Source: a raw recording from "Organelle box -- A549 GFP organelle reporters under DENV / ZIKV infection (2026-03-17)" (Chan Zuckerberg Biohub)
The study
Live A549 human lung adenocarcinoma cells, each well carrying one GFP-tagged organelle marker, were imaged in 3D every 6 h on a spinning-disk confocal, either uninfected or infected with dengue or Zika virus.

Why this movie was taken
It is one of nine fields from dengue well C2 with this marker, part of a systematic collection that also has Zika (well D2) and uninfected (well A2) fields; it was not chosen for what it shows. Two grey panels show the same field. Left: GFP-tagged H2BC21, a chromatin marker, as a maximum projection that may not span the full cell depth, shown at gamma 0.7 with fixed contrast; the brightest parts can saturate. Right: label-free phase, one plane, reconstructed from brightfield. Scale 0.353 µm per pixel. There are only 5 frames, at 0, 6, 12, 18 and 24 h after the first frame; filming began a few hours after virus was added, exact delay and dose not given. No channel reports which cells are infected. Cells can move, divide or detach unseen between frames; bleaching, drift and focus are uncorrected. Fields of one well may overlap and are not independent replicates.

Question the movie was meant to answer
Do the number, shape and chromatin appearance of the nuclei, and the look of the cells in phase, change over 24 h in a dengue-exposed well, and if so, how?

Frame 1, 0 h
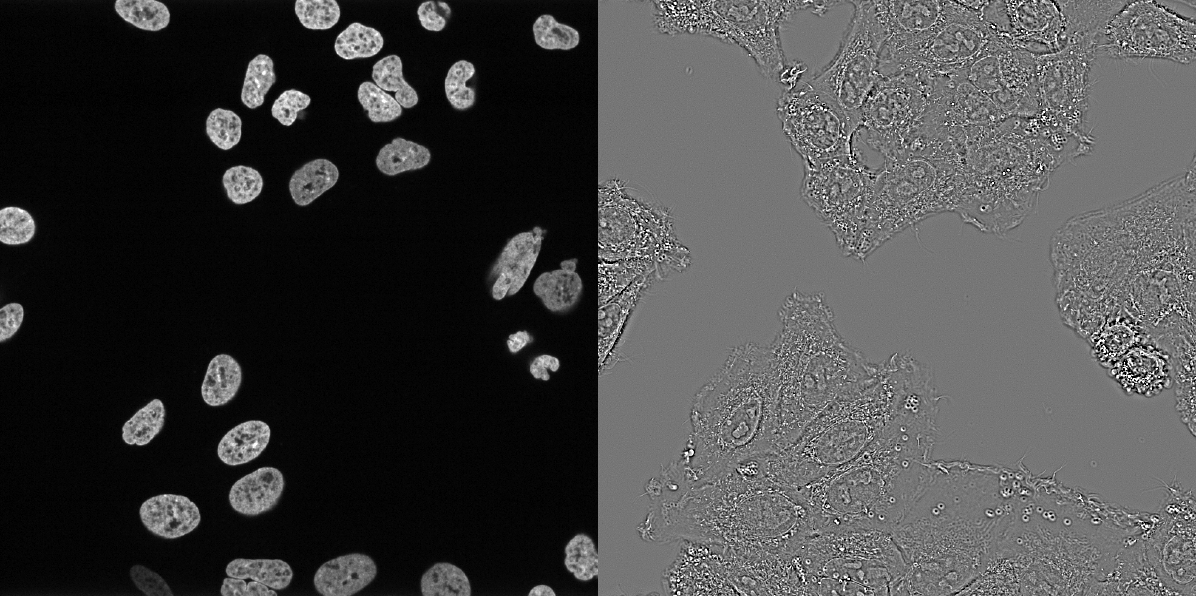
A549 cells are lung-derived epithelial cancer cells that spread, crawl and divide as attached islands. H2BC21 is a core histone built into nucleosomes, so its GFP signal maps DNA packing: brighter patches are denser chromatin, and the dark holes are mostly nucleoli, where chromatin is sparse. Dengue virus replicates on ER membranes in the cytoplasm, but in liver cells its capsid protein also enters the nucleus and binds core histones, H2B included [PMC3164731]. A nuclear change could therefore be direct, or follow from stress, an altered cell cycle or death. The next 24 h test whether such changes appear, though nothing here identifies infected cells.

Now, a few hours after virus was added, most cells look like intact interphase cells. About 30 nuclei, some cut by the field edge, are mostly smooth ovals with textured chromatin and clear nucleoli, and I see no obvious mitotic figure. Phase shows flat, granular cells in islands separated by open substrate, with thin spread margins. Several nuclei are bean-shaped or lobed, and two near the right-hand island carry small protrusions; such irregularity is common in cancer lines and is not evidence of infection. Beside them, two small, bright, misshapen nuclei (about 55 and 75 µm², against a field median near 190) sit in a pair of abutting, compact, coarsely granular cells. The pairing suggests sisters that have just divided and not yet respread, though stressed or dying cells could look alike. This is the baseline, but not a pre-infection one.

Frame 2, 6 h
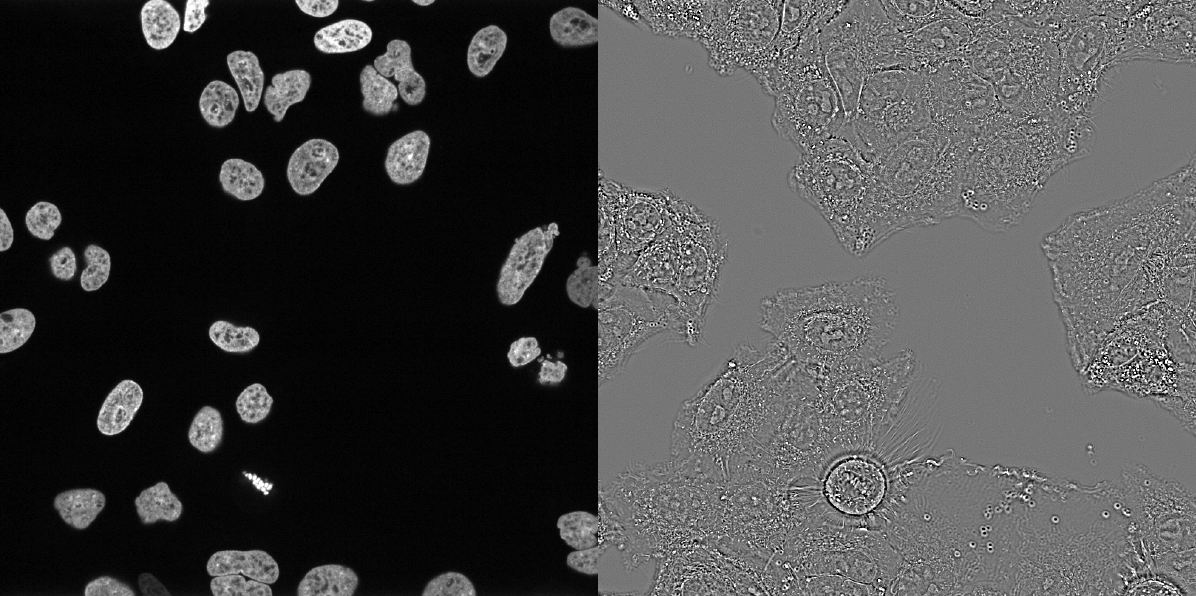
The cells are still cycling and moving. In the lower island one cell has entered mitosis: its H2BC21 signal has collapsed into a short, saturated bar of tightly packed chromosomes, most likely a metaphase plate seen edge-on. Phase supports this, showing a smooth sphere held by retraction fibres, the adhesive threads left when a flat cell rounds up to divide. A second rounded cell with such fibres is cut off by the lower right corner, its chromatin out of view. The same island now holds two pairs of smaller, similarly textured nuclei where larger single ones sat, probably sisters from divisions between frames, though migration could also explain them. The left-hand island has advanced into view, so part of the rise to high thirties in nuclear number is movement.

The two small, bright nuclei persist, now larger (roughly 80 to 100 µm² each) and in flatter cells. That is what recent daughters do as they re-expand and respread, and it argues against dying cells. Chromatin specks lie between them, suggesting micronuclei from missegregation, or fragmentation. Other interphase nuclei keep ordinary texture and nucleoli, with no field-wide change attributable to dengue.

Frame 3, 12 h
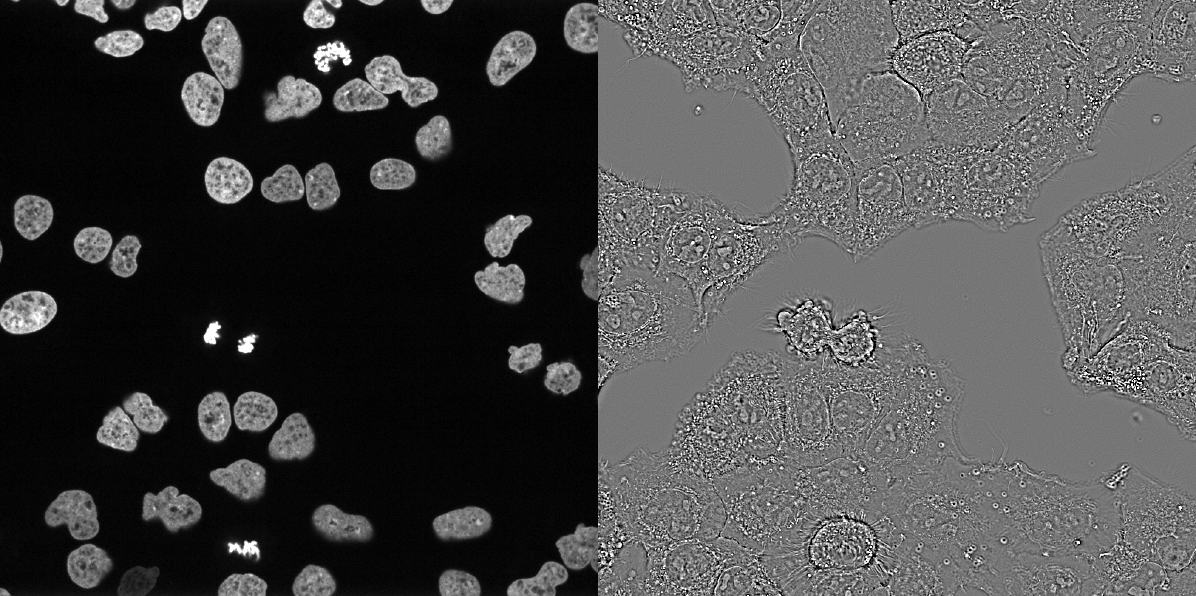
The population is proliferating: three cells are dividing at once, each at a different stage. In the upper island, condensed chromosomes form a loose, irregular cluster, probably prometaphase. At the top of the lower island, where a bean-shaped interphase nucleus sat at 6 h, two saturated chromatin masses have separated and phase shows a furrow pinching the cell in two, so this is late anaphase or telophase. Lower down, another round cell holds a plate-like bar. It lies about 24 µm from the 6 h metaphase and in place of an interphase nucleus, so it is probably a different cell. The 6 h metaphase has probably completed its division, because two matched nuclei of about 200 µm² each, in spread cells, now lie at and beside its former place.

Other close pairs sit where single large nuclei were, probably sisters from unseen divisions. In the right island a nucleus of about 340 µm² with a protrusion has given way to two of about 165 and 200. Such divisions help raise the count from high thirties to just over fifty, slivers at the field edge included. Migration adds too: the left and upper islands have joined. The two small nuclei have enlarged in spread cells, still favouring recent daughters over dying cells.

Interphase chromatin keeps its texture, so I see no general mitotic block or widespread death, though infected cells remain unidentified.

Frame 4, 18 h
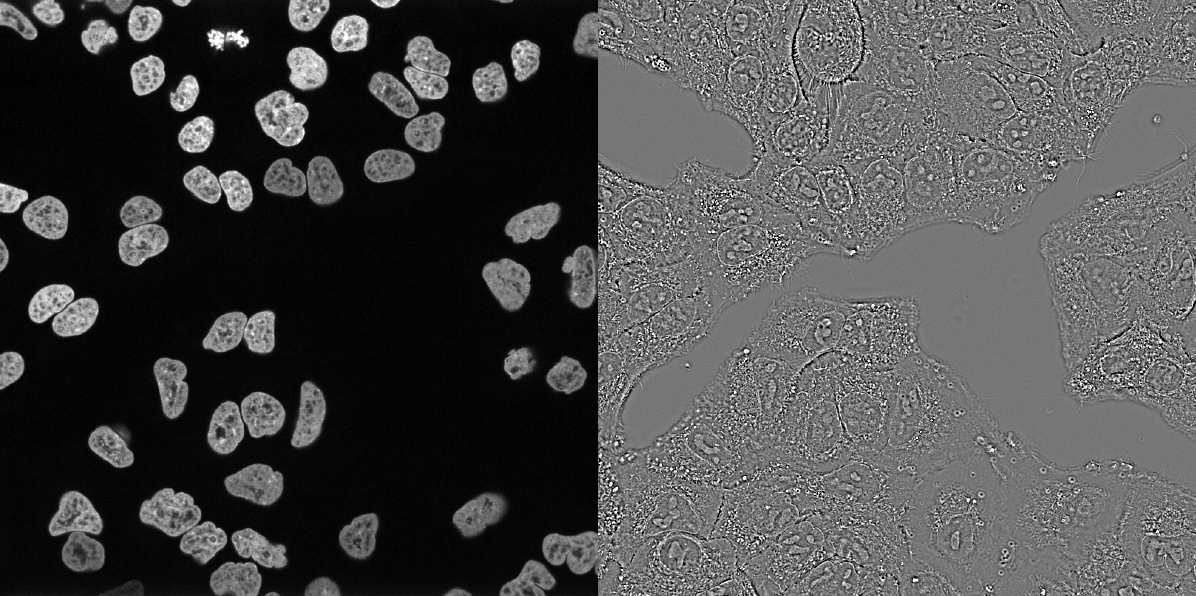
The dividing cells are getting through mitosis. The telophase pair at the tip of the lower island has become two interphase nuclei with open chromatin and nucleoli, and phase shows both cells flattened again. Each nucleus now covers about 150 µm², from about 40 as a condensed mass. Where the plate-like bar was, two irregular nuclei now lie side by side in spread cells. They are probably its daughters, which argues against arrest there. Two bright, rounded nuclei flank the place of the upper island's 12 h prometaphase, and are probably its daughters too.

In the left and upper islands, two large nuclei have each been replaced by a close, matched pair of smaller ones, probably divisions completed between frames. A newly rounded cell in the upper island holds condensed chromosomes in two loose clumps, probably prometaphase, though early anaphase is possible. It stands near where a large interphase nucleus lay at 12 h, so it is probably a different cell from the 12 h one. Division, with some migration, adds roughly ten nuclei, and the islands have spread to narrow the gap.

The two small nuclei have barely grown since 12 h, and one, partly out of focus, stays lobed. They are expanding more slowly than these fresh daughters, perhaps after a faulty division, though nothing here shows the cause. Chromatin elsewhere looks ordinary, so no dengue-linked change is evident.

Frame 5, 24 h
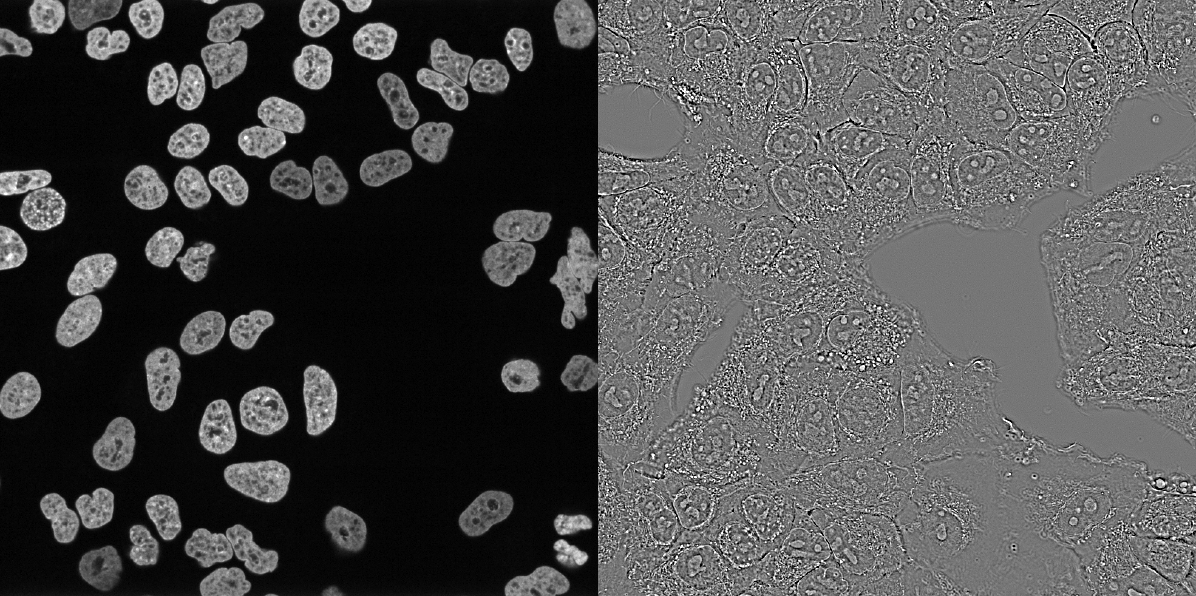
The population is still dividing, so nuclei now number in the mid-sixties, about twice the baseline, with some of the gain from migration. Where the upper island's prometaphase cell stood, two interphase nuclei lie close together, probably its daughters. The large lobed nucleus nearby has given way to a matched pair. At the lower left, two large nuclei, one triangular and one lobed, have been replaced by four smaller ones in compact cells, probably two more divisions completed between frames. At the lower right edge, two compact, bright chromatin masses of about 85 µm² each replace one lobed nucleus, and phase shows a border between their two cells, so they are probably just-divided sisters still decondensing. In the left island, a round nucleus has turned coarsely granular, probably prophase condensation.

The spreading islands have largely closed the gap between the upper and lower sheets. A few nuclei are abnormal: a misshapen one with protrusions in the left island and a large ragged shape at the right edge, probably overlapping nuclei. Missegregation, crowding or infection stress could each explain them.

The small lobed nucleus is now rounder, smoother and larger, at about 140 µm², so its abnormal shape was not lasting. Overall, this field shows proliferation without widespread chromatin change or death. With unknown infection and no uninfected comparison in this movie, a subtler dengue effect remains possible.

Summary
A549 cells grow as attached islands, and H2BC21 in their nucleosomes reports how tightly DNA is packed. That packing rises sharply as chromosomes condense and loosens as daughter nuclei re-form. At 0 h the cells were in interphase, apart from one compact pair that had probably just divided, and about 30 nuclei mostly showed open texture and nucleoli. At 6 h one cell had rounded up and aligned its chromosomes in a probable metaphase plate; by 12 h two matched nuclei had probably replaced it. At 12 h three other cells were dividing, at probable prometaphase, a plate-like stage and late anaphase or telophase. By 18 h the telophase pair had decondensed and respread, and the other two had probably divided too, while another cell was condensing its chromosomes. At 24 h probable new sister nuclei lay at the lower left and lower right, and nuclei numbered in the mid-sixties. Division drove much of this rise, and migration into view added to it. Meanwhile the left, upper and lower islands spread and joined, so cells covered about 90% of the field, from about 63%. Infection was never observed directly.

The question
The movie answers partly. Nuclear number roughly doubles from 0 to 24 h, and phase shows islands merging and cells rounding up, dividing and flattening again (6, 12 and 18 h). Most nuclei remain textured ovals with nucleoli; their median area falls only slightly, from about 190 to 170 µm², and their texture contrast does not change. The strong chromatin changes are transient and fit mitosis, and lobed or misshapen nuclei are present from 0 h onward. I see no widespread condensation, fragmentation or cell loss, though a cell could detach unseen between frames. Whether dengue changed anything is not settled: infected cells are unmarked and 0 h is already post-exposure. One uninfected field of the same series also roughly doubles its nuclei (about 26 to 59), with similar area and texture and some lobed nuclei, so no dengue effect stands out here, but one field per condition cannot exclude a modest one. Few cells may have been infected, or 24 h may be too short. In other work, A549 cultures fully infected with dengue looked like mock at 28 h, although many cell-cycle proteins had fallen [PMC3966871], so normal appearance does not rule infection out.

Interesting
1. A curved nucleus in the upper island, already narrowed at 0 h, appears dumbbell-shaped at 6 and 12 h, and two apposed nuclei occupy its place at 18 and 24 h, with what looks like a cell border between them in phase. A cell that divided unseen, or two overlapping nuclei that moved apart, fits better than one lastingly constricted nucleus. Confidence is low between the first two. Lamin and membrane labels with imaging every 5 min would decide.

2. The probable daughters of the 12 h plate-stage cell are still lobed at 24 h, whereas the telophase pair re-formed smoother nuclei by 18 h. Missegregation or faulty envelope assembly could explain this, but a neighbour was lobed too, so crowding is also possible. The shape is clear, the lineage moderately sure. Frequent imaging with centromere and lamin markers, in infected and uninfected wells, would test it.

3. The two small nuclei near the right-hand island, with chromatin specks between them at 6 h, grow from about 55 and 75 µm² to about 140 over 24 h, and at least one becomes rounder. They are probably sisters from a division just before 0 h. The telophase daughters reached about 150 µm² within 6 h, so this pair expanded slowly, perhaps after a faulty division or under stress. Confidence is high for enlargement, moderate for origin, low for cause. Earlier lineage tracking, then γH2AX and viral-antigen staining, would help.

